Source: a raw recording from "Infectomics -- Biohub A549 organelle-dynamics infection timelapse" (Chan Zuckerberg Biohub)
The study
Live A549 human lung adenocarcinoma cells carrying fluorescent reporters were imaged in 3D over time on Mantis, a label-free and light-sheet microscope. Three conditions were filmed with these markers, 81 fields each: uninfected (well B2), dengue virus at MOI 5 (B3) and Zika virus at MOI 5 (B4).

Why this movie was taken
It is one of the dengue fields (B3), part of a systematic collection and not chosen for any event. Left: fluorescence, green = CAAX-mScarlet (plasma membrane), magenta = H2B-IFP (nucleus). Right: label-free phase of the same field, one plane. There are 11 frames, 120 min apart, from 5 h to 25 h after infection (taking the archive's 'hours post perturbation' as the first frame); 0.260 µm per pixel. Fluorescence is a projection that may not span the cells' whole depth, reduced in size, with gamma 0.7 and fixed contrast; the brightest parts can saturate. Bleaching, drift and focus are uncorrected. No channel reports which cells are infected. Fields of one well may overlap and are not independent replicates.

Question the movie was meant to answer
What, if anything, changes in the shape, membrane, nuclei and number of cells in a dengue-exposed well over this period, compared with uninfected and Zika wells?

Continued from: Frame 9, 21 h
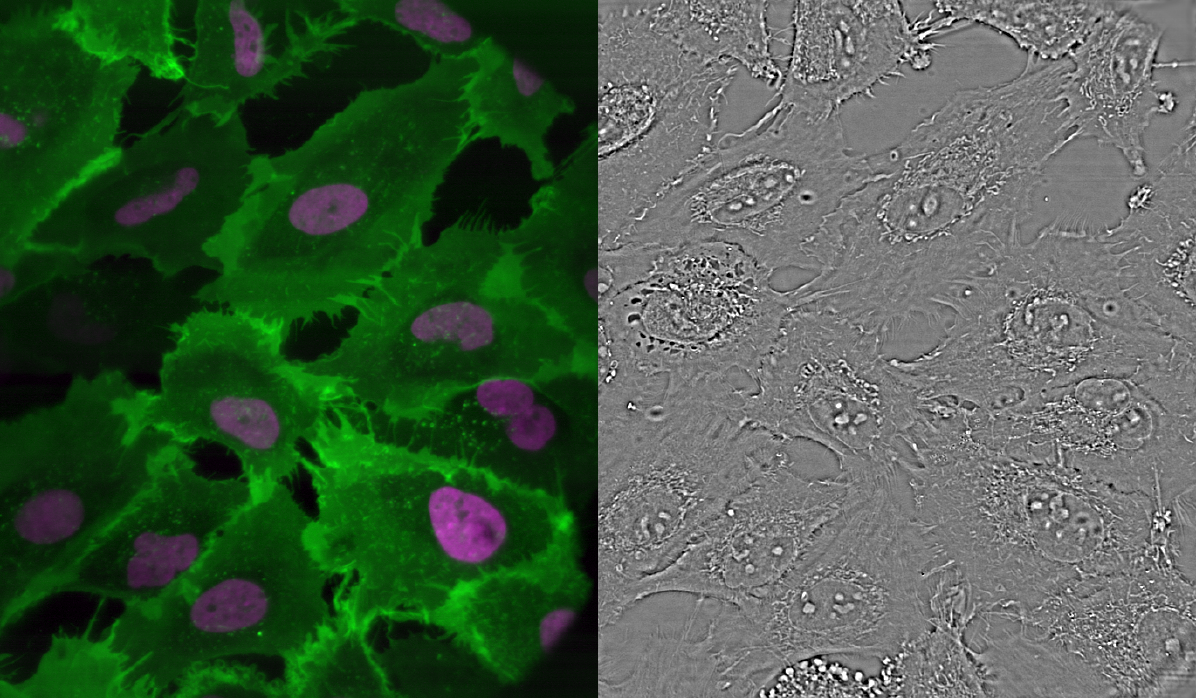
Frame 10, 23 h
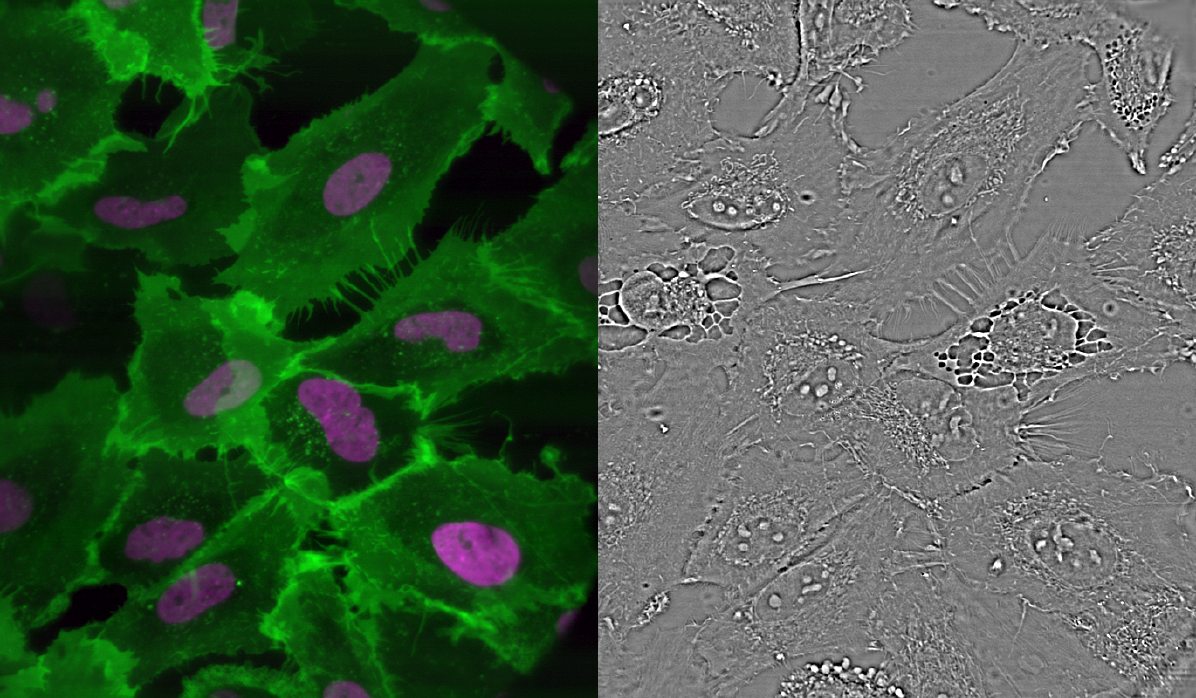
At least three cells now have strongly vacuolated cytoplasm, the clearest candidate for a dengue effect so far. The reporter-poor cell's small perinuclear bodies have become large, tightly packed vacuoles. A cell above the strongly labelled one, merely granular at 21 h, is now ringed by them, and the upper-right cell has a foamy cluster. CAAX draws no clear rims around the vacuoles in the labelled middle cell, perhaps favouring swollen ER over plasma-membrane-derived macropinosomes, though swollen endolysosomes remain possible. Zika virus can cause extensive ER-derived vacuolation in other cells (PMC6971992). No comparable vacuolated cell is visible in two uninfected fields of this experiment, while a Zika field and another dengue field contain vacuolated cells at this time. That fits a flavivirus effect without showing that these cells are infected. They stay attached with uncondensed chromatin, so this is not visible apoptosis, and their unaffected neighbours could be uninfected or at an earlier stage.

The cell with two nuclear lobes has migrated inward, trailing retraction fibres; its chromatin now looks continuous, favouring one bilobed nucleus. A neighbour's membrane overlaps half the central nucleus.

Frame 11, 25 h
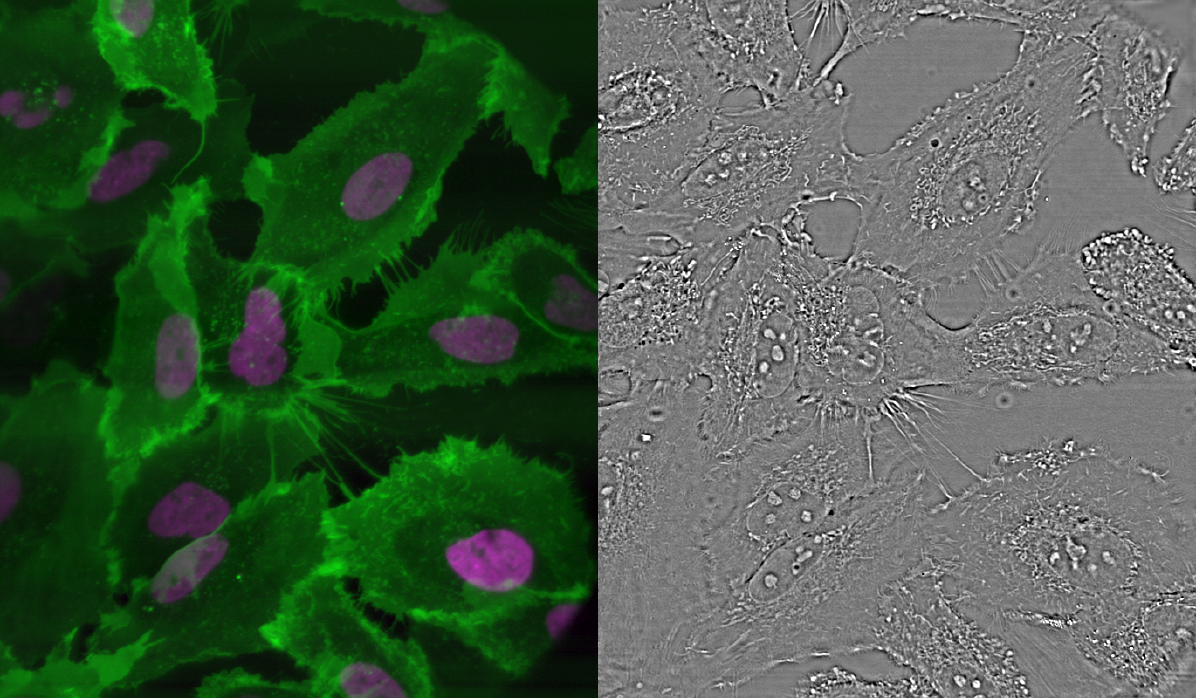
The vacuolated cells have largely recovered within two hours. The cell above the strongly labelled one and the upper-right cell now show granular cytoplasm instead of large vacuoles; the reporter-poor cell keeps only small dark pockets among its organelles. Nucleoli remain in focus in the middle cell, so a focal shift in the single phase plane is an unlikely full explanation. Such rapid reversal differs from the progressive vacuolation leading to paraptosis-like death described for Zika (PMC6971992), and leaves swollen ER, endolysosomes and macropinosomes all possible. A shared handling or osmotic pulse fits less well, because cells in two other dengue fields and a Zika field are vacuolated at 25 h, while none is evident in two uninfected fields. The middle cell's nucleus has changed from notched to oval, but it was notched at 21 h before large vacuoles appeared, so they cannot be the notch's only cause.

The cell with the lobed nucleus has moved up and left, stretching retraction fibres back to its lower neighbours while its nucleus stays constricted. Its left neighbour has narrowed beside it. At the right edge, a thick, granular cell has entered.

No death is evident at 25 h. This field shows division, motility and reversible vacuolation; only the vacuolation sets it apart from the uninfected fields compared, and nothing ties it to infected cells.

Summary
A549 cells form a motile epithelial sheet, balancing protrusion, contractility, adhesion and division. From 5 to 9 h, cells migrated and spread into gaps. By 11 h one cell had rounded, with condensed chromatin and a halo of CAAX-labelled retraction fibres; flat neighbours at 13 h, with nearly equal H2B, suggested it had divided. A second, inferred division probably gave the paired cells that were ringed by ruffles at 15 h and flat by 17 h, as expected when daughters rebuild adhesions in G1. A division around 17 h is less certain because mitosis was missed. At 19 h a further cell rounded, and two nuclei with about half its H2B each were present at 21 h. From 17 h, traction reopened gaps crossed by fibres, and nuclei deformed reversibly as cells moved. One reporter-poor cell had small perinuclear vacuoles at 21 h. At least three cells were strongly vacuolated at 23 h, but mostly granular again at 25 h. Dengue normally replicates on remodelled ER in this window, but this movie shows neither virus nor ER directly.

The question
The movie answers this partly. Shape changed continually through migration, rounding (11 and 19 h), respreading (15 h) and gap formation (17-25 h). Ruffles and fibres came and went. Most nuclei stayed uncondensed, with clear nucleoli; dents reversed, and one was present from 5 h. H2B dimmed by more than half in both the strongly labelled and central nuclei, and similarly in uninfected fields, so bleaching or reporter loss is likelier than dengue. Labelled nuclei rose from about 11 to 14, against 18 to 23 and 20 to 25 in two uninfected fields and 24 to 23 in a Zika field; cells crossing the field edges make these rough, and they do not show reduced growth. I saw no clear death through 25 h. Vacuolation is the best candidate effect. It appeared in the Zika field from 21 h and in two other dengue fields at 23-25 h, but was not evident in two uninfected fields. That supports a link to flavivirus exposure, from few fields and one well per condition, without showing which cells were infected.

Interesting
1. Several cells became vacuolated together at 23 h and recovered by 25 h. Zika can swell the ER into vacuoles (PMC6971992), but endolysosomes or macropinosomes could also swell. I have high confidence in the vacuoles, moderate confidence in their link to virus-exposed wells and low confidence in the compartment; single-plane phase may exaggerate the recovery. Score blinded fields of all three wells in all phase planes, then image ER, LAMP1, dextran and viral NS3 or dsRNA.

2. An upper-left cell had a separate chromatin body at 5 h and a multilobed or multimicronucleated nucleus from 13 h; its chromatin bodies stay near that edge through 25 h. It probably survived with a segregation defect that predates any late dengue effect. Confidence is high for the abnormal nucleus and moderate for continuous identity, since the cell is cut by the field edge. Lamin and cGAS staining would test this, including any effect on antiviral signalling.

3. The strongly labelled cell's nucleus repeatedly dented and recovered, probably from traction or crowded organelles. Deformation is clear; cause is uncertain. Image actin and ER before and after myosin inhibition.

